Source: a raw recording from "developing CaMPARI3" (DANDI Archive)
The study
CaMPARI is a fluorescent calcium sensor that violet light converts permanently from green to red while calcium is high. It also dims reversibly when it binds calcium, opposite in sign to GCaMP. The authors expressed CaMPARI1 and candidate variants in mice with viral vectors and compared them by two-photon imaging of living visual cortex.

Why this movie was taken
It is one of many recordings made to compare variants. This mouse (P60) received CaMPARI1 variant 14 by retro-orbital injection of a PHP.N-capsid virus. It was imaged at 950 nm, about 100 µm deep, during visual stimulation; stimulus type and timing are not stored. Left: fluorescence, darker when calcium rises. Right: same area, dimming below each pixel's 85th percentile in this clip, in noise units, white for more dimming. Clip 0 to 59.6 s, 0.4 s per frame (12 raw frames averaged), smoothed; a 172x172 px crop of a 512x512 field, from raw frames 2252-4051 of 9640. Crop and excerpt were placed using the authors' traces, so are not a random sample. Faint flickering mottle is noise; movement, bleaching, stray light or vessel shadows can also show, and motion and bleaching were not corrected. Scale not recorded.

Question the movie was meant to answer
Does this variant's fluorescence change during visual stimulation, and if so where, when and by how much?

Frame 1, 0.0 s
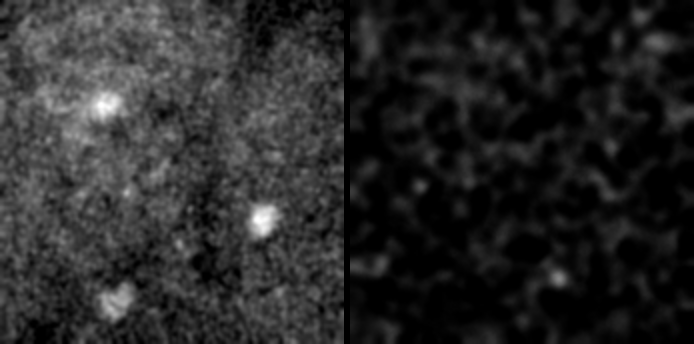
The tissue is the visual cortex of a living mouse, about 100 µm down, near the border of layers 1 and 2. Three compact bright bodies are probably neuronal somata carrying a lot of CaMPARI1 variant 14, set in a dimmer, grainy haze that is likely neuropil: axons, dendrites and synapses too fine to resolve here. The darker band running between the labelled cells may be the shadow of a vessel above.

When a neuron fires, voltage-gated channels let calcium into its soma and dendrites. In CaMPARI, calcium drives calmodulin to wrap its target peptide, which dims the unconverted green form reversibly; pumps and exchangers then clear the calcium and fluorescence should recover. Activity should therefore appear as a transient loss of light, and the experiment asks whether visually driven input produces one large enough to see, in somata or in neuropil.

At this moment the cells look close to rest. All three somata are bright, and none stands out in the dimming map, which holds mostly weak mottle at noise level and a few small spots away from them. Brightness alone cannot give resting calcium, since expression level also sets it, so the informative comparison is each cell against itself over time.

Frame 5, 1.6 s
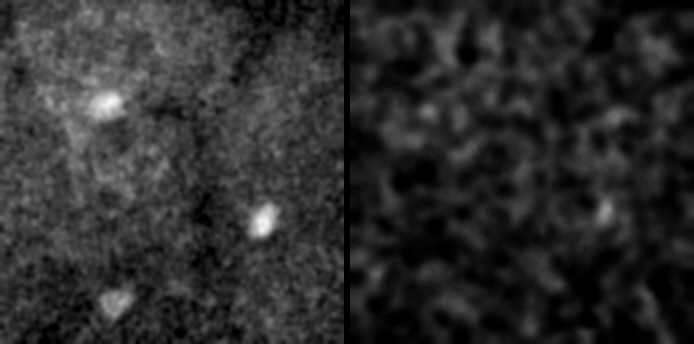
The neuropil may be starting a weak, widespread calcium rise, while the three somata change only slightly. From about 0.8 s, dimming builds across much of the field, most evenly in the haze around and above the upper soma, and is still increasing at 1.6 s. If this is calcium, it is probably entering many fine axons and dendrites at once as shared input reaches this patch, with each process contributing too little to resolve. The signal is still close to the mottle, so a small change in focus or overall brightness could also produce it.

Measured as light above the surrounding haze, the lower soma has lost about 15%, the soma across the dark band about 11% and the upper one about 8%. The most distinct dimming spot lies toward one side of the soma across the dark band. Calcium spreading through a soma should dim it evenly, so this lopsided loss is a poor candidate for a spike response. Sideways movement does not explain it either, because the tissue has shifted by less than about 3% of a soma's width; a slight focus or brightness change is the likelier alternative.

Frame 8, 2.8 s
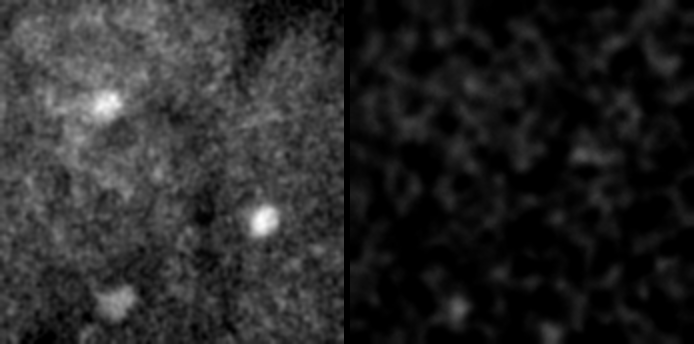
The neuropil's weak, field-wide dimming peaks around 1.6 to 2.0 s, then fades over the next 0.8 s as the haze brightens again. If calcium caused it, pumps and exchangers are now clearing it from many fine processes and the sensor is letting go. That would be fast for this sensor family: purified CaMPARI1 releases calcium at about 0.29 per second, a half-time near 2.4 s (PMC6202339), although variant 14 in warm neurons may be quicker. The soma across the dark band recovers over the same period, from about 10% below its own level to 3%. Haze and that cell changing together fits a brief shared change in focus or brightness at least as well as calcium.

The lower soma behaves differently. It has lost about 16% of its light above the haze and holds that loss at 2.8 s while the rest of the field quiets. The loss lies more on one side of the cell and is only two to three times the cell's frame-to-frame scatter, so a small somatic calcium rise is possible but not established. No soma has yet clearly responded as a whole.

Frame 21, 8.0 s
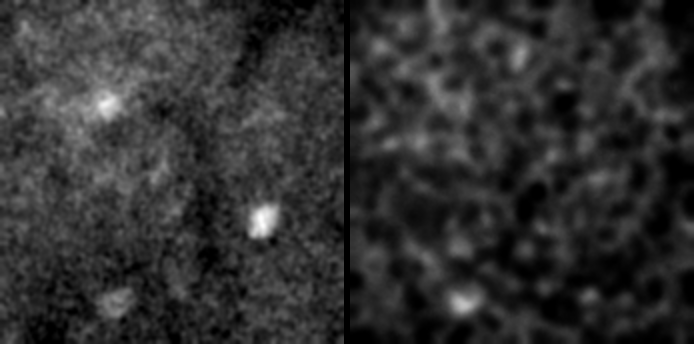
The lower soma begins to lose light before the neuropil does, and is now the best candidate for a calcium response. Its earlier partial loss was gone by 5.6 s. While the haze was still quiet the cell fell again, by about 8% at 6.4 s, 16% at 6.8 s and 22% at 7.2 s, reaching 35% of its light above the haze at 8.0 s, when the dimming covers most of its body. Spiking that opened calcium channels and raised calcium throughout the soma would do this, with CaMPARI binding the calcium as it accumulates.

The neuropil follows. It stays quiet from 3.6 to 7.2 s, then dims more strongly than in the first episode, most steeply from 7.2 to 8.0 s and clearest around the upper soma, as synchronous input to many fine processes could cause. The upper soma is about 17% down, not clearly more than at 5.6 s, when it dipped alone.

The soma across the dark band has lost only about 3% of its light above the haze, which argues against a drop in illumination. The lower cell's head start also argues against one shared cause. A focus shift remains possible, because it could spare a cell centred at another depth.

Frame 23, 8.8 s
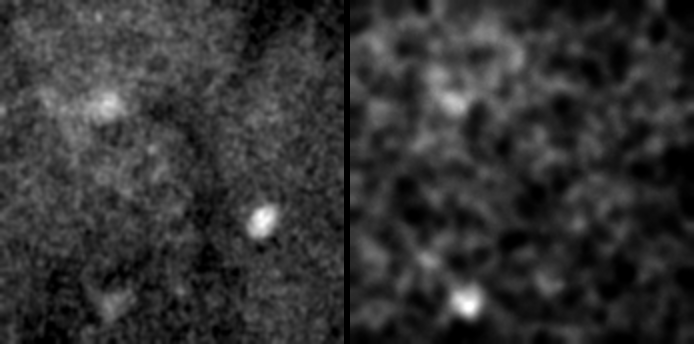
The lower soma's dimming deepens through 8.4 and 8.8 s, to about 46% of its light above the haze, and becomes a compact patch over its body while the cell fades into its surroundings. This would fit continued spiking: calcium accumulates and occupies more CaMPARI.

The upper soma now joins in, with about 25% lost at 8.8 s. The loss is at first spread over the haze beside and above it and then concentrates on the cell body. The neuropil as a whole has stopped falling, but it holds near its dimmest level rather than recovering, so somata and fine processes are dim together and their signals are not yet separated in time.

The soma across the dark band keeps its light to within about 3% of the level above its surroundings, so a uniform loss of excitation light is unlikely. The upper soma looks more diffuse, as a focus shift would also cause. Neither soma has recovered yet, so calcium is favoured for the lower cell but not proven.

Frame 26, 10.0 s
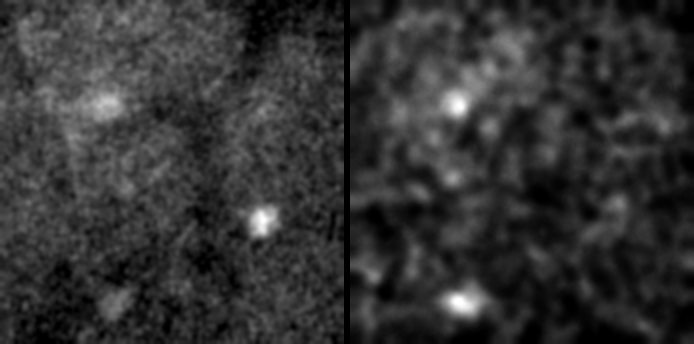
The upper soma now appears to be loading with calcium while the lower one stays loaded. The upper cell's dimming holds at 25% through 9.2 s, then strengthens to a compact, body-sized patch of about 32% by 10.0 s. If calcium is the cause, continued spiking is probably bringing it in faster than pumps and exchangers remove it, so more CaMPARI becomes calcium-bound. The lower soma has stayed 42 to 46% down since 8.4 s, which sustained firing, slow somatic clearance or slow sensor release could all explain.

The haze also stays near its dimmest level at 9.6 and 10.0 s, so the input to fine processes is probably still going on.

No sideways movement accompanies this: the tissue stays in place to within about 3% of a soma's width. Fine structure in the haze loses contrast, as expected if the labelled processes themselves dim, although mild defocus would do the same. The soma across the dark band is now about 10% down, with the loss heavier on one side. A slow change of focus could therefore contribute to both somatic responses, and recovery remains the missing test.

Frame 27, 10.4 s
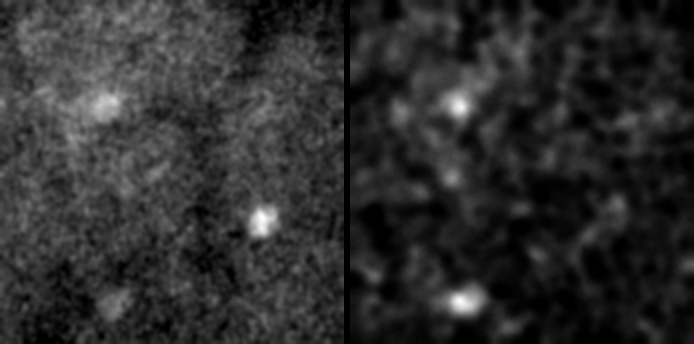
The neuropil appears to be clearing calcium sooner than the two dimmed somata. Dimming in the haze around and above the upper soma weakens from 10.0 to 10.4 s, while the upper and lower cell bodies stay about 31% and 44% down. Fine processes have a lot of membrane for their volume, so pumps and exchangers can empty them quickly. A soma clears more slowly and may still be receiving calcium from spikes. One step is short, so this recovery is provisional.

The soma across the dark band hardly changes over this step, so little new movement occurs here. A focus offset already present could still hold both somata dim. A weaker spot below the upper soma also persists, possibly a process or an out-of-focus cell. Neither soma has recovered.

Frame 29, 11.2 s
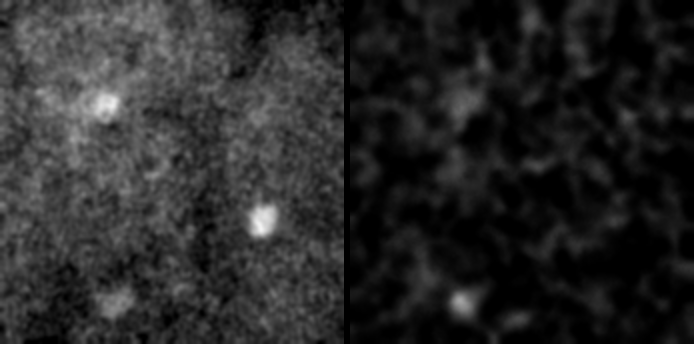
The upper soma now begins to recover, the reversal I was waiting for, but it is far from finished. Its loss falls from about 31% at 10.4 s to 25% by 10.8 s and 18% by 11.2 s, while the cell brightens into a sharper body. If calcium caused the loss, spiking has probably slowed or stopped, pumps and exchangers are lowering calcium, and the unconverted sensor is releasing it. The surrounding haze has quieted almost to its level before the episode, so the neuropil recovery that began by 10.4 s holds and the soma clearly lags behind it.

The lower soma is also only part way back. Its patch shrinks and weakens from 44% to 34% and still stands out at 11.2 s, perhaps because it took up more calcium or is still firing. Two somata still dim in a nearly recovered haze favour cell-specific calcium over a shared brightness change.

Focus is not excluded: the upper cell sharpens as it brightens, so tissue returning to plane could account for part of the recovery, and cells at different depths need not return together.

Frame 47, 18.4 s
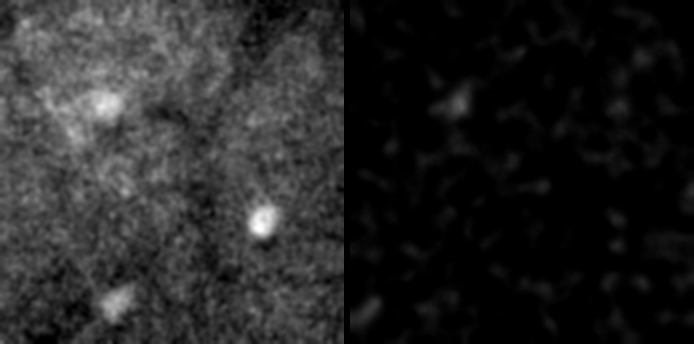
The lower soma completes its recovery, in two steps. Its loss eases from 34% at 11.2 s to about 27% by 12.4 s, then lingers between 20 and 26% for nearly five seconds, and disappears quickly between 17.2 and 18.4 s. Slow unbinding from CaMPARI alone should give a smooth, decelerating return, so the plateau followed by a quick release fits continued low-rate firing that then stopped. A late change of focus could also have removed the last part.

The upper soma takes a different course. It remains 15 to 20% down until about 13 s, recovers fully by 14.4 to 14.8 s, then dims again from 15.6 s to about 23% at 18.0 s. It is still 23% down at 18.4 s, when the small spot on its body stands out because the neuropil is at its quietest so far. One cell brightens while the other is dim, and the haze around both is recovering, so no shared drop in light explains it. A weak calcium rise from a few spikes is a reasonable reading of the upper cell's second dip. The tissue has not moved sideways, but a tilt or focus shift acting differently at the two depths remains possible.

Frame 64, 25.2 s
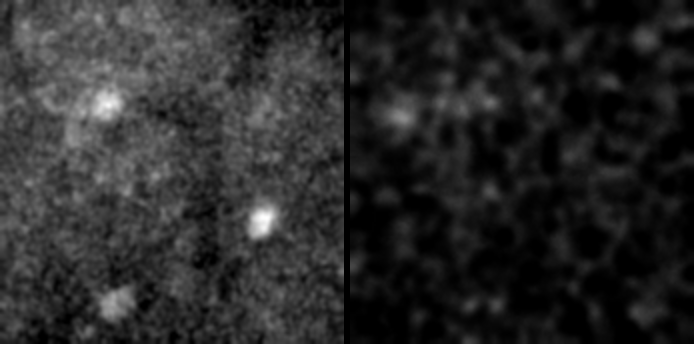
The neuropil shows two brief, weak bouts of field-wide dimming, while no soma repeats its earlier large response. The haze is almost silent at 20.8 s, dims broadly by 22.8 s, is quieter again at 24.0 s and dims once more by 25.2 s. Short bursts of shared input could do this, with calcium entering many thin processes and being cleared within about a second, although that is fast for a sensor derived from CaMPARI1. The local peak at 25.2 s lies beside the upper soma, where a faint strand of haze has also lost light, so a dendrite or an out-of-focus cell could be active there.

The upper soma recovers from its 18.4 s dip by 19.6 s and reaches its brightest level so far near 21.6 s. It then dips by about 13% with the bout at 22.8 s, returns by 24.0 s and is about 14% down at 25.2 s. The lower soma also falls 10 to 14% after 23.2 s. These small losses are near the cells' own scatter. Sideways movement is too small to cause the bouts; a small shift in depth or a change in overall brightness cannot be excluded. The 8 to 12 s episode remains the only strong somatic one so far.

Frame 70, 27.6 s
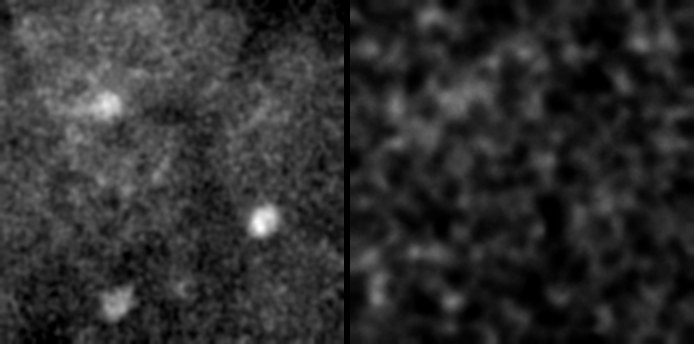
The upper soma takes up a small but lasting calcium load, if its loss of light is calcium, while the neuropil recovers and dims again around it. The cell is about 21% down at 25.6 s and stays there at 26.4 s, when the haze has already returned most of the way to rest. It is still 16% down at 27.6 s. A soma that stays dim while its surroundings clear is what a few spikes and slow somatic release would give, and a shared drop in light would not.

The local loss beside this soma is strong at 25.6 s and weaker by 26.4 s. As it clears, a strand running sideways into the cell becomes visible, which could be a dendrite whose CaMPARI is releasing calcium or one drifting back into focus.

Broad neuropil dimming then builds from 27.2 to 27.6 s, the third bout since 22.8 s. Bouts roughly 2.4 s apart might reflect repeated visual input, but three are too few, and stimulus timing is unknown. The lower soma has recovered to within about 10% and the soma across the dark band to within 5%, so the lasting loss is confined to the upper cell. A local focus change is not excluded.

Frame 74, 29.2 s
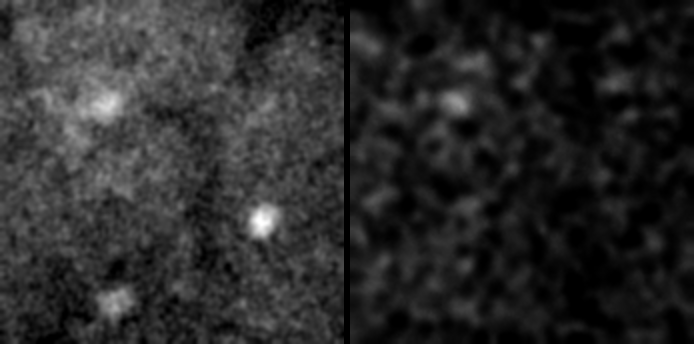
The upper soma holds and slightly deepens its small loss of light while the neuropil only begins to clear. The cell was already 16% down at 27.6 s and reaches about 25% by 28.4 s, where it stays at 29.2 s, concentrated in a spot on the cell body. A few further spikes could do this, because a soma empties more slowly than thin processes and CaMPARI lets go slowly. The loss is smaller than the 32% reached by the same cell in the earlier episode, and the cell looks more diffuse, so a focus shift could contribute.

The neuropil's field-wide dimming breaks into patches by 28.4 s but keeps about four fifths of its depth at 29.2 s, so fine processes have not yet returned to rest.

The soma across the dark band is about 12% down at 28.4 s, mostly toward one side, and 7% down at 29.2 s. A loss this small and lopsided, arriving with the haze bout, is more likely shared dimming or a slight focus change than a spike response. The lower soma does not dim as a whole, so there is no repeat of the earlier joint response.

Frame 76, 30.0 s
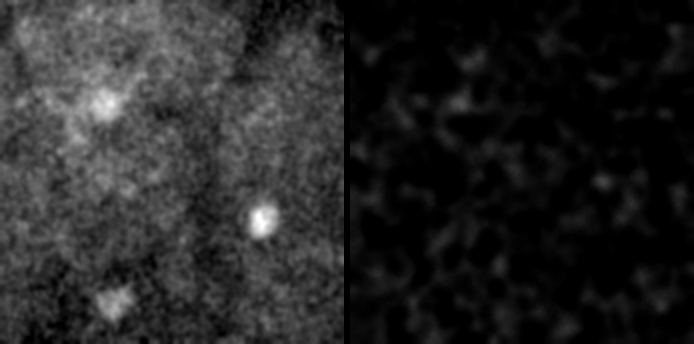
The neuropil now clears faster than the upper soma. The haze brightens across the whole field between 29.2 and 30.0 s, giving back about half its loss, although it has been quieter before. The upper soma goes only from about 25% to 19% below its own level, so most of its small loss remains at 30.0 s even though its spot has faded along with the surroundings. If this is calcium from a few spikes, pumps, exchangers and CaMPARI's slow release are still working through it. A soma trailing its surroundings fits the larger episode at 8 to 12 s.

The evidence is modest. The upper cell looks more compact as a thin process slanting away from it becomes clearer, so tissue returning to focus could do part of this. The lower soma is about 11% down, within its usual scatter, and the soma across the dark band about 4%, so any lasting response is confined mainly to one cell.

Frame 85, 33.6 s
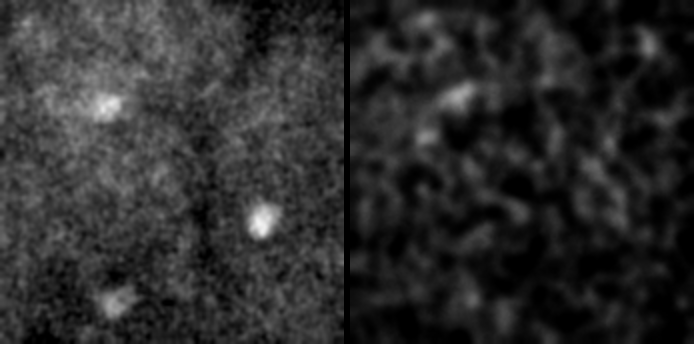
The upper soma finishes its slow recovery by 32.4 s, about 3 s after the loss was deepest, and then dims again as the neuropil does. The haze near 32.0 s is as quiet as at any earlier point; weak dimming at 32.8 s becomes broad by 33.6 s. Synchronous input opening calcium channels in many fine processes could do this. The pause also weakens my tentative 2.4 s rhythm.

The lower soma again moves early: it is 12% down at 32.4 s, 18% at 32.8 s and about 21% at 33.2 s, before the haze has fallen far. This is much less than at 8 to 12 s but follows the same order, so a small calcium rise there is possible.

The upper soma is about 21% down by 33.6 s, with the loss strongest along its upper edge, where the slanting process has faded. A small bright patch just below and beside that cell dims too, perhaps a dendrite or out-of-focus cell. The tissue has not shifted sideways, so the edge may be where calcium first loads, or another process overlying the cell. The soma across the dark band is about 10% down. Whether the upper cell's loss spreads over its whole body is the next test.

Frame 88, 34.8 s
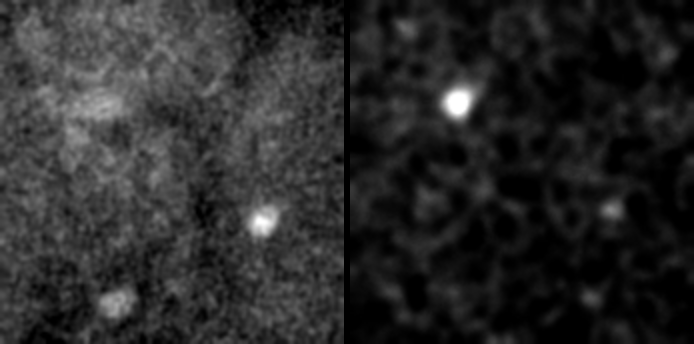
The upper soma now shows its strongest loss of light so far, probably a large calcium rise from a burst of spikes. The loss at its upper edge strengthens at 34.0 s, fills a compact, body-sized patch by 34.4 s and reaches about 54% of its light above the haze at 34.8 s, as the cell fades almost into its surroundings. That passes the whole-body test. A short tail of dimming points along the slanting process, perhaps a dendrite loading too.

The neuropil diverges: its dimming peaks at 34.0 s and has lost about a third of its depth by 34.8 s, while the soma is still falling. The spot beside the soma clears over the same time.

The other cells change modestly and in the opposite direction by the end. The lower soma goes from about 20% down at 33.6 s to 11% at 34.8 s. The soma across the dark band reaches its largest loss so far, about 14% at 34.4 s, heavier on one side, and is easing at 34.8 s. Both follow the haze, so only the upper cell has a large response of its own. A thin process beside the dark band sharpens as the soma fades, so a focus shift could contribute. Recovery is the next test.

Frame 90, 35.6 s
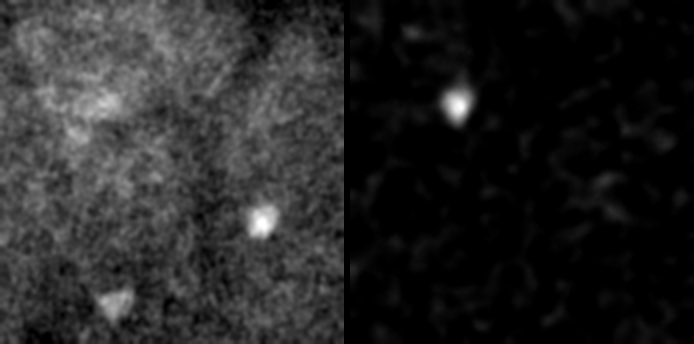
The upper soma begins to recover while its surroundings are already near rest. Its patch keeps a strong core through 35.2 s, then eases from 53% to 48% at 35.6 s as a compact bright spot starts to return in the cell body. Spiking has probably slowed, so pumps and exchangers can lower calcium and CaMPARI can begin to release it.

The neuropil falls almost silent and its haze brightens across the field, yet the soma still holds nearly all of its loss. This separation makes a shared drop in light a very unlikely cause and fits slower clearance in a soma, slow sensor release, or both. The short slanting tail fades by 35.6 s, ahead of the soma, as a thin dendrite emptying faster would, though it was barely above the mottle.

The lower soma and the soma across the dark band have returned to within about 9% and 7% of their own levels, following the haze. The tissue has not moved sideways, but a thin process beside the dark band stays sharp, so a small refocusing contribution to the upper cell remains possible, and its recovery has only started.

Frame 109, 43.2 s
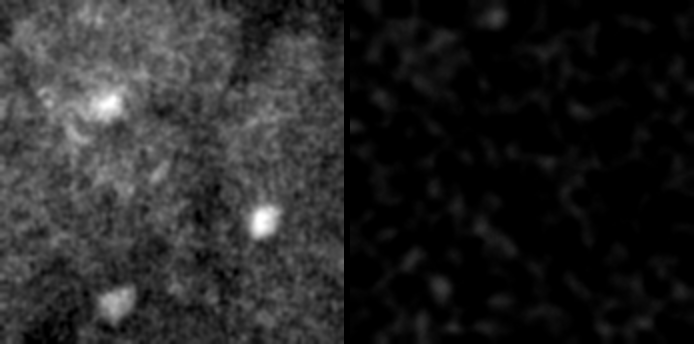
The upper soma completes its recovery, passing the test set at 34.8 s. Half of its loss is regained by 36.4 s, about 1.6 s after the deepest point, a third remains at 36.8 s, and a weak tail of 11 to 16% lasts from 37.2 until 38.8 s before it is gone by 39.6 s. The cell is a compact bright body again at 40.8 to 42.0 s. Spiking has probably stopped, so pumps and exchangers bring calcium back toward rest and CaMPARI releases it. The tail could be the last slow clearance or unbinding: purified CaMPARI1 releases calcium with a half-time near 2.4 s (PMC6202339), slower than the main return here. Full return of the light shows a reversible change, not bleaching.

The soma across the dark band stays within about 7% of its own level throughout, and the lower soma shows only one small dip, about 14% near 39.6 s. This favours calcium in one cell over a shared focus shift, although a local shift cannot be excluded.

The neuropil is almost silent at 36.8 s and stays quiet apart from a faint dip near 40 s, with patchy dimming again by 43.2 s, strongest above the upper soma but barely above mottle. The upper cell is slightly softer then, without a dimming patch of its own, so no new response is established.

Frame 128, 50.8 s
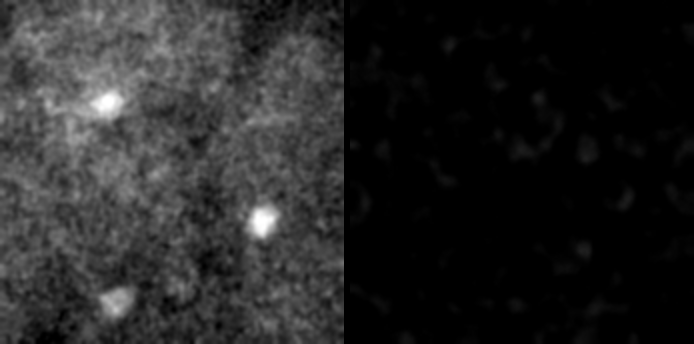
The upper soma may take up a small calcium load near 48.4 s and clears most of it by 49.6 s, much less than at 34 to 35 s. A loss of light, small at 47.2 s, grows to about 22% at 48.0 s and 24% at 48.4 s over the softened cell. It is still 20% at 48.8 s, 9% at 49.6 s, and by 50.8 s the soma is compact and bright again. A few spikes, followed by calcium extrusion and release from CaMPARI, could explain this, though it appears in few frames.

The neuropil, quiet at 44.4 s, dims weakly and patchily from 45.2 s. Around 48.0 s the loss is about twice as deep around and above the upper soma as in the tissue across the dark band, which suggests local input rather than a field-wide drop in light. The haze has already turned by 48.4 s and is nearly silent by 48.8 s, when the soma keeps most of its loss. The soma therefore trails its surroundings again, as at 35.6 s, which favours a cellular signal, although a local focus shift remains possible for so small an event.

The lower soma loses at most about 13% and the one across the dark band about 7%, so the joint response of 8 to 12 s has not returned.

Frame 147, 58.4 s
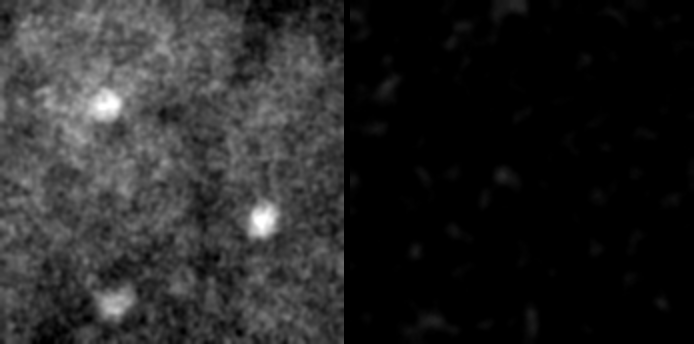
The cortex stays close to rest for about 8 s, with no sign of another large calcium rise in any of the three neurons. Their somata remain bright, and the neuropil shows only a faint scatter of dimming at 53.2 s, near-silence at 56.0 s, and a few weak spots by 58.4 s, none covering a cell body. Spiking is probably sparse, so resting extrusion keeps calcium low and most CaMPARI calcium-free, although single spikes could go undetected.

This quiet stretch acts as a control for chance variation. The upper soma dips by only about 8% at 53.2 s, the lower one wanders upward by as much as 12%, and the soma across the dark band stays within about 5%. The losses of 46% in the lower cell and 32% and 54% in the upper one are far outside this range, and the upper cell's dips of 22 to 25% are also clearly beyond it. The tissue was just as steady sideways during those episodes, so lateral movement does not explain them, though a shift in depth remains possible. Both haze and somata are at least as bright now as at the start, which argues against substantial bleaching. Without stimulus times, no episode can be called visually driven.

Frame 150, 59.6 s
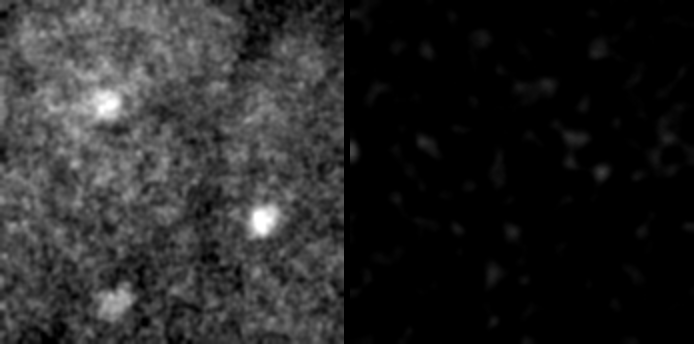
The cortex ends the clip at rest, with no new calcium rise in any of the three neurons. All three somata stay visible without a body-sized loss of light, and the neuropil shows only small spots that do not build into a shared episode. The slightly denser scatter at 59.6 s comes with coarser grain across the whole field, so it is probably noise rather than many fine processes becoming active.

Over the minute, the sensor's fluorescence does change, and reversibly. Around 8 to 12 s the lower soma loses up to 46% of its light above the haze and the upper one 32%; from 34 to 36 s the upper one loses 54%, by far the largest change of the three at that time. The upper cell also shows smaller dips of 22 to 25% near 18, 26 to 29 and 48 s that outlast the haze around them. Bursts of spikes, followed by calcium extrusion and release from CaMPARI, remain the best explanation, most securely for the 34 to 36 s episode. The weaker neuropil bouts cannot be separated from changes in focus or overall brightness, and their quick return is fast for this sensor. A visual origin is unproven without stimulus times.

